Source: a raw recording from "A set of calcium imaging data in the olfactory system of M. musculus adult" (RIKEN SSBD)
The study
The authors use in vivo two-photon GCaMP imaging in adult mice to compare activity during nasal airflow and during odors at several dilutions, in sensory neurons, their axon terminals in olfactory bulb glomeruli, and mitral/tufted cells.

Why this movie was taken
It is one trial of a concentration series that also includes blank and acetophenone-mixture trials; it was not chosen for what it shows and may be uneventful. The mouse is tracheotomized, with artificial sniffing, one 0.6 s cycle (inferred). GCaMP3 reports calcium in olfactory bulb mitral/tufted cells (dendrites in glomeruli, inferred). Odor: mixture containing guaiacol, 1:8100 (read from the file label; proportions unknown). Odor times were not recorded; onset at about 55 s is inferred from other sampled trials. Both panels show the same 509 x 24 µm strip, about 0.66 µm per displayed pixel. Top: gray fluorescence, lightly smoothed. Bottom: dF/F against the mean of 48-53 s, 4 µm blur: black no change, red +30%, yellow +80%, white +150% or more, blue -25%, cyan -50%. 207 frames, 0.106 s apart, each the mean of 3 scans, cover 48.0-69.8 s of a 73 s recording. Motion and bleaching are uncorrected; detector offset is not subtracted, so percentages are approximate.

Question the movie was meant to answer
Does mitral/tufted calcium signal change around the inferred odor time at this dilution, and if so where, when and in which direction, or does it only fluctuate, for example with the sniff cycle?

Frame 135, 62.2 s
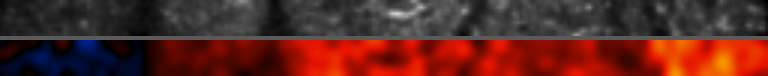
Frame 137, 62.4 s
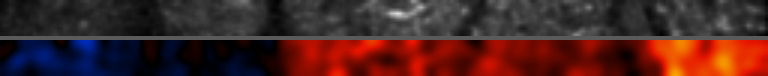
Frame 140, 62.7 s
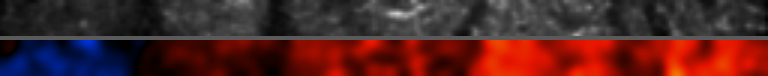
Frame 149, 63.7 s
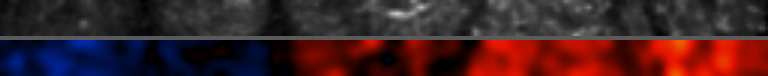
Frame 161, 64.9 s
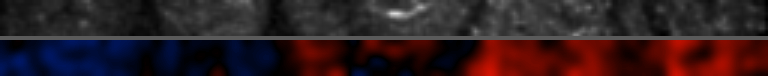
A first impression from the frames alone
Sniff phase of one glomerular territory reverses after the odor, and the reversal outlasts the raised calcium. Seen: before the odor these dendrites turned upward slightly ahead of the rounded glomerulus (about 0.06 s). Afterwards they repeatedly peak and trough about 0.1-0.2 s behind it. The lag is still there at 68-69.8 s, when their level is back within pre-odor swings. The notes report the small lead throughout a blank trial and the same reversal in other odor trials. Inference: a few seconds of odor may leave a short-lived trace in spike timing, through slower sensory input, changed interneuron inhibition or odorant lingering in the mucus. The background does not predict this. Alternative: a small residual slow transient could shift the apparent phase, and frames are 0.1 s apart.

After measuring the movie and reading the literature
Odor leaves a delayed sniff rhythm behind
In one mouse, after about six seconds of odor three neighbouring patches of olfactory-bulb neuropil kept following each artificial sniff but about 0.1-0.2 s later than before, in four of four odor trials and not in the one blank, while an adjacent glomerulus kept its timing; the recordings contain only a few sniffs showing whether the delay outlasts the raised calcium.

First, the limits. No sensory-terminal movie, odorant trace or sniff-pressure record exists for this field, recordings stop before recovery, and everything comes from one mouse, so the cause is untested. Few cycles speak to the claim that the delay outlasts raised calcium.

Glomeruli in this tracheotomized mouse follow every artificial sniff even without odor, each with its own timing. The late-joining neuropil at the far right (F) leads the rounded glomerulus (B) by about 0.06 s before odor and lags by about 0.14-0.16 s afterwards, to the end of the movie. F has moved, by about a third of a cycle, and B has not. Trough and peak move together. Over four odor trials F lags B in 0 of 40 cycles before and 48 of 48 after; in the blank, 2 of 22.

Slow decay, motion, background, gamma, crosstalk and the averaging of three scans per frame do not produce this. Nor would simple indicator slowing, which would shrink the rhythm, and strongly active territory A becomes earlier during odor.

Two corrections matter. F is already late during odor, and more so afterwards. And it is not alone: neighbours D and E barely change timing during odor yet are late after it in 44 and 48 of 48 cycles (blank 0 and 1 of 12). A is inconsistent (25 of 48). So mere persistence of the odor-time rhythm is insufficient for D and E.

Does the delay outlast the calcium? Only 7 post-odor F cycles, in three trials, are at or below the pre-odor range. All seven are later than before odor, but one of these is from this movie, and in acetophenone 1:2700 the lag shrinks to +0.01 s as the response dies. In acetophenone 1:300 F has not recovered. The claim is supported, not established.

Adaptation is my first guess: A nearly loses its rhythm after odor, and F's cycle resembles its odor cycle minus its usual early cycle. F's preserved amplitude speaks against it. Lingering odorant and altered bulbar inhibition are close rivals.

The inferred source paper (Iwata et al. 2017) concerns odor phase and could not be read, so the shift during odor is very probably known. The nearest papers opened report adaptation delays of 4-24 ms (PMC4672005) and post-odor activity patterns (PMC13066794), neither with a post-odor sniff-phase shift in the passages read. Patterson et al. 2013 was inaccessible. What remains as possibly new is the post-odor re-timing, especially in territories not re-timed during odor.

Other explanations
(1) Lingering odorant sampled each sniff at falling concentration, about 25%. For: F and D stay raised for seconds, only 7 of 48 post-odor F cycles are back at baseline, and in acetophenone 1:2700 the lag shrinks to +0.01 s as the response ends. Against: D and E are unshifted during odor at every dilution opened; F's odor-period shift is not ordered by dilution; lag persists in 4 of 5 cycles with F at or below range in that trial. Needs a measured odorant clearance; not available.
(2) Changed bulbar inhibition, intrinsic after-effect or cortical feedback, about 25%. For: D and E shift only after odor, when their drive falls. Against: nothing here separates it from peripheral adaptation.
(3) GCaMP kinetics at raised calcium, about 3%. One slow pole cannot delay this rhythm by more than 0.15 s and at a 0.12 s delay would leave 30% of amplitude; A at 2-3 times baseline moves EARLIER by 0.1 s.
(4) Slow-transient leakage, motion, crosstalk or frame averaging, about 2%; tested and rejected.

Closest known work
Nearest opened: PMC4672005, adaptation delays excitatory mitral/tufted responses by a median 4.1 ms, sharp ones by 15-24 ms. Same direction; differs by being during odor and roughly ten times smaller. 
PMC13066794 (opened in passages): inverted OFF responses in mouse glomerular mitral/tufted imaging lasting seconds to about a minute. Same: a post-odor trace. Differs: activity patterns; no sniff phase in passages read.
Left as new relative to these: a sniff-phase delay of about 0.1-0.2 s after odor, including territories unshifted during odor.
Not opened: Iwata et al. 2017 (inferred source); PMC3761593 Patterson et al. 2013, odor afterimage (not in the open collection). Either could contain this.
PMC7378796 (opened): sniff-locking and odor-evoked phase change; no post-odor phase in passages read.
PMC8369031 (opened): adaptation review; none in passages read.
PMC3432043, PMC3027679 (opened): recorded 5 s after odor; passages read give no post-odor phase result.
PMC3610170 (opened): offset responses from sniff bursts, which the inferred fixed artificial sniff rate would exclude.

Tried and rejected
Rejected: slow decay (blank rhythm on the real decay, additive and multiplicative); sniff-locked motion (<=0.16 px); offset, gamma and background; crosstalk (sharp borders near 475 and 650 px); sniff-clock drift (blank 1.6685-1.6705 Hz, B stable); frame averaging (simulation); first-order indicator slowing; 'one territory only' and 'after odor only'.
Measurements against the reading: lag falls to +0.01 s in the last cycle of acetophenone 1:2700, and D there returns to -0.017 s re B at 68-69.9 s against -0.075 before; F is still 1.44 of baseline at the end of acetophenone 1:300 and 1.08 in guaiacol 1:2700, just above its pre-odor range; A is inconsistent (25 of 48 cycles) and too weak to phase reliably after acetophenone 1:300; D meets the criterion in 44, not 48, cycles; F1 and F2 disagree late in acetophenone 1:2700.
Not runnable: sensory-terminal phase, odorant clearance, sniff pressure, full recovery, other animals.

